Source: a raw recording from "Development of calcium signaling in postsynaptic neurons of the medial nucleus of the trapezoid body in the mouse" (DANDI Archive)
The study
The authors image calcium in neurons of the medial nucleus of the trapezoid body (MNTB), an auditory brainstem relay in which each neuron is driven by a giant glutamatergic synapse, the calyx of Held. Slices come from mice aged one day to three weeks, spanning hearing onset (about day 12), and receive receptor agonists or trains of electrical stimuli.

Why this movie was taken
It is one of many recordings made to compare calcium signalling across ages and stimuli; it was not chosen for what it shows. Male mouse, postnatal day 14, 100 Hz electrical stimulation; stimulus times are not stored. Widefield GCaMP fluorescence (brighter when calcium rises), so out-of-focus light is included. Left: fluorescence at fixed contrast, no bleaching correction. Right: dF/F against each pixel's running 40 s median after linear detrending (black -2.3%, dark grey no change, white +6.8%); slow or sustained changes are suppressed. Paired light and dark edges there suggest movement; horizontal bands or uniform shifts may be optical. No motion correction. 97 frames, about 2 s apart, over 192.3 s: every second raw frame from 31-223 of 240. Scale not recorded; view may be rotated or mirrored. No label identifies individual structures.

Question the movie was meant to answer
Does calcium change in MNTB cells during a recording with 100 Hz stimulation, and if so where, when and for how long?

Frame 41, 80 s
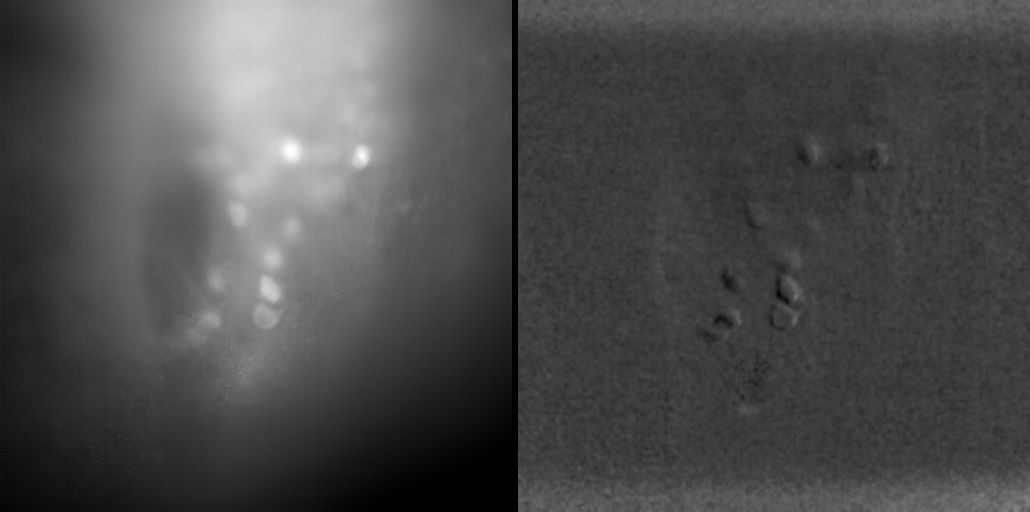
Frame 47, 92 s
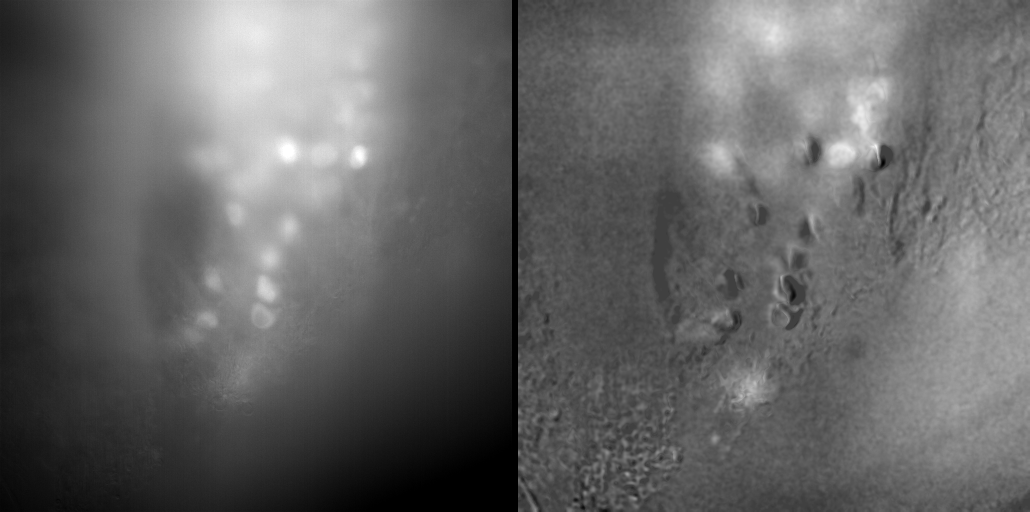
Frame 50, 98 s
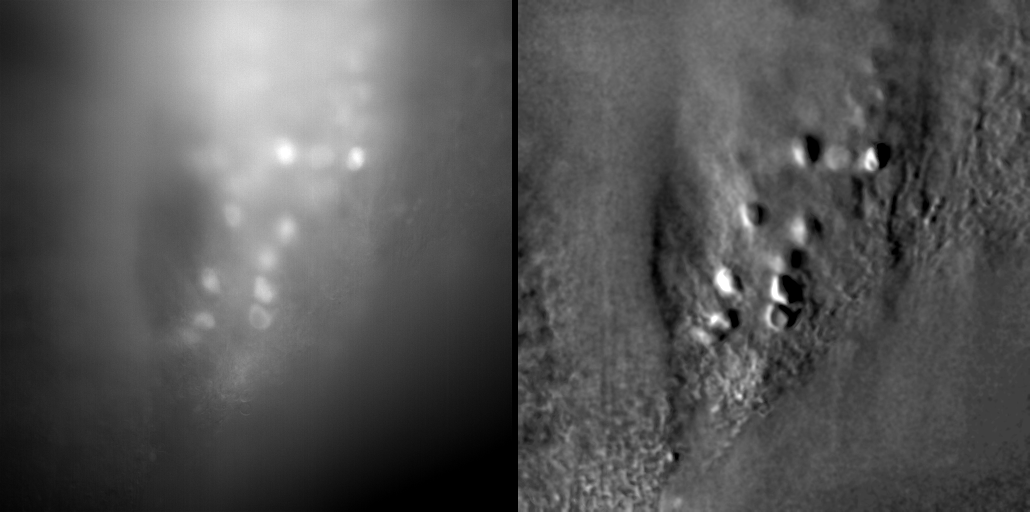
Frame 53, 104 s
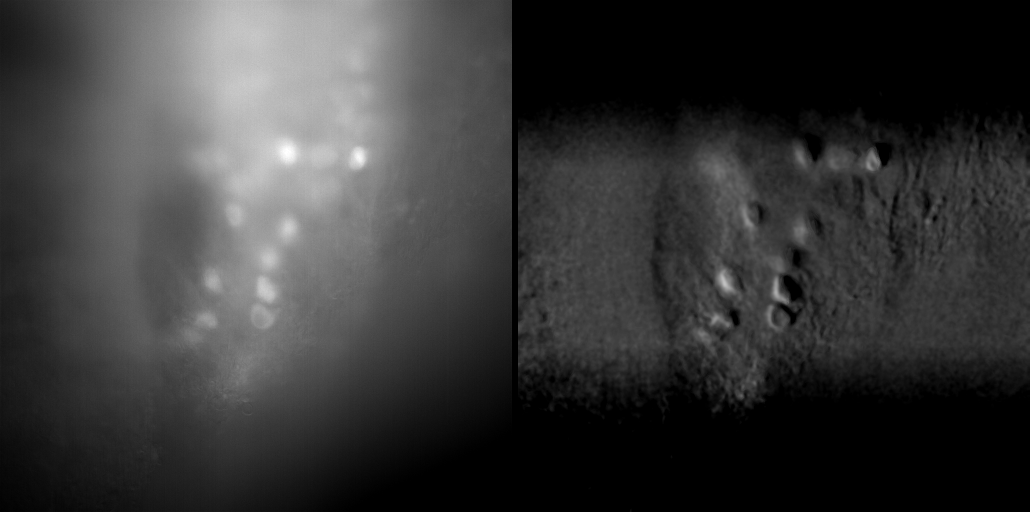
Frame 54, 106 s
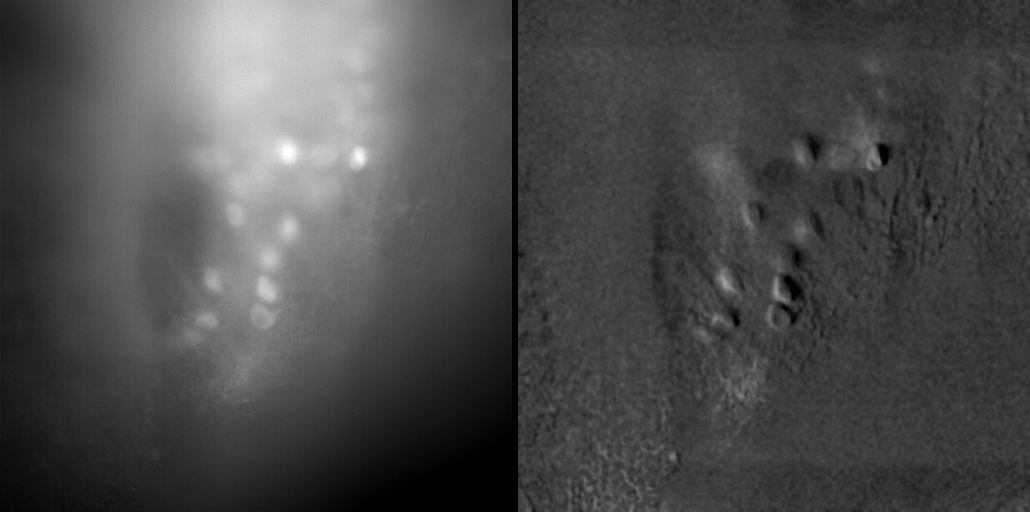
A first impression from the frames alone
One fast, selective brightening in a mosaic of cells, with close neighbours almost unchanged. Seen: the middle soma, the top column soma and haze patches fill between 90 and 92 s. At 98 s the upper flank soma is also strongly filled, while other clear somata show mainly paired edges. The notes measured gains of about 80-120% over local surround in three somata and little more than a tenth in the others. Known: a calyx normally drives its MNTB neuron reliably, so intact inputs should recruit most cells. Inference: the mosaic may reflect surviving or recruited axons, direct or antidromic excitation of some cells, or differences in indicator or health. The coincident slice jump prevents a firm calcium reading.

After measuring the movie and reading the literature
Only some auditory relay neurons brighten after stimulation
In one mouse brain-slice movie, 7 of 28 detected cell-like spots (three of them cells with large gains) brightened at about the time expected for a train of electrical pulses while most neighbours did not, which fits the known fact that only some of these cells keep a working, stimulated input in a slice; the cause was not tested.

First, what could not be tested: the stimulus time is not stored, and this file has no blocker, graded current, per-cell recording, agonist test of silent cells or tdTomato channel. Why only some cells brighten is therefore inference.

In the MNTB each neuron is normally driven by one giant terminal, the calyx of Held, whose axon crosses the midline; in a slice some axons are cut or missed by the electrode. The patchy brightening is real. Among 28 spots chosen from the baseline alone, 7 pass a fixed criterion: three somata with large gains, a far lower flank cell that barely passes, and three blurred patches. Among nine unclipped, hand-marked somata, three gain roughly 75-180% over local surround and six change by -6 to +24%. Those percentages rest on a small subtracted baseline; uncorrected rises are 11-14% against 1.5-5%.

The slice jumps about 6 px at the same time, so motion had to be excluded. The gains survive per-cell registration, the middle and flank cells are not brighter at the same displacement in frames 1-3, and the top-column cell stays bright after the tissue returns. Against this, focus does change in the lower left, the top-column baseline drifts, and the middle cell's profile broadens slightly. The three somata stand; the blurred patches and small flank rises are less secure.

The movie's processing could not make this pattern. I used the fluorescence panel, not the running-median panel. Fixed contrast clips the left bright soma, which I exclude. Every second raw frame is dropped, which coarsens timing but cannot create selectivity. Widefield light mixes depths, which can blur cells together and adds the haze.

The rise spans raw frames 121-125, matching a 5 s train. By the same criterion two of five other movies respond, in 2 of 40 and 3 of 63 spots; three have none, including both P21 movies.

The best explanation is selective recruitment. The nearest paper opened, the source, reports that about half of patched cells fired reliably and others gave EPSPs alone, then averages calcium over 8-12 cells. The fractions here are lower than half, so sensitivity, depth or health probably contribute. The saturation rival weakened: its correlation of -0.67 in ten hand-picked somata is -0.02 in 28 spots. A 2002 paper with this use in its title was not opened.

What is left is modest: an imaged example, in one field, of a split the authors describe electrically. Repeating the train with blockers, then AMPA on the same cells, would test the cause.

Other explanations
1. Indicator saturation or poor health of bright cells: about 20% as main cause. For: ten hand-picked somata gave Spearman -0.67, p=0.03 between baseline contrast and gain; GCaMP-filled neurons in neonatal cortical slices do not join evoked activity. Against: with 28 baseline-selected spots the correlation is gone (rho -0.02, p=0.90), though that set includes blurred patches; column 4, upper left and lower flank match the upper flank in baseline contrast (29-31 against 28) yet change 0.5, -1.8 and 4 units against 21. In other movies the correlation is mixed (rec_16244195 -0.42, rec_16244219 +0.32).
2. Direct or antidromic excitation of some cells: about 10%; untested.
3. Motion or focus: about 5% for the three somata as main cause. For: focus does change in the lower left; sharpness per contrast rises in the lower flank (8.9 to 10.5) and the lower texture sharpens, so the lower flank's +14% is probably partly focus. More likely for the blurred patches and far lower flank, where I do not claim calcium firmly.
4. Out-of-focus light from deeper cells: explains the diffuse haze and part of the uncorrected rise in non-responders (+3.6 to +11.5 display units).
5. Stimulus light or illumination change: at most the brief field-wide veil.

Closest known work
Nearest opened: PMC13679670 (the source). Same preparation and stimulation; shows the split between firing and EPSP-only cells electrically. Left over here: an imaged, unaveraged view of such a split in one field, with the cause untested.
PMC13197447 (passages opened): weaker, facilitating non-calyceal inputs to MNTB on fibre stimulation, gerbil and shrew; no match for 'calcium imaging'.
PMC11232372 (passages opened): GCaMP-filled neurons in cortical slices do not join evoked activity; supports rival 1.
PMC3289649 (passages opened): no match on this point beyond calcium entry routes.
Not opened: Billups, Wong and Forsythe 2002, 'Detecting synaptic connections in the medial nucleus of the trapezoid body using calcium imaging' (reference 27 of the source); by title it is the same use of evoked calcium to find connected MNTB cells, a lead only. Hamann et al. 2003, not opened.

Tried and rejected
Lateral motion and refocus as sole cause for the three somata. Baseline brightness as sole cause (the -0.67 correlation did not hold with 28 baseline-selected spots). Detecting cells on baseline plus response: replaced, because it favours responders; rec_16244201, whose list was cut off there, is now counted. The earlier statement that all radial profiles stay unchanged: withdrawn for the middle cell. Exact raw units: neither gamma gave slope 1 against the right panel (0.61, 0.87). Judging the left bright soma: clipped. Edge objects in other movies: not pursued. Search for the 2002 paper failed.

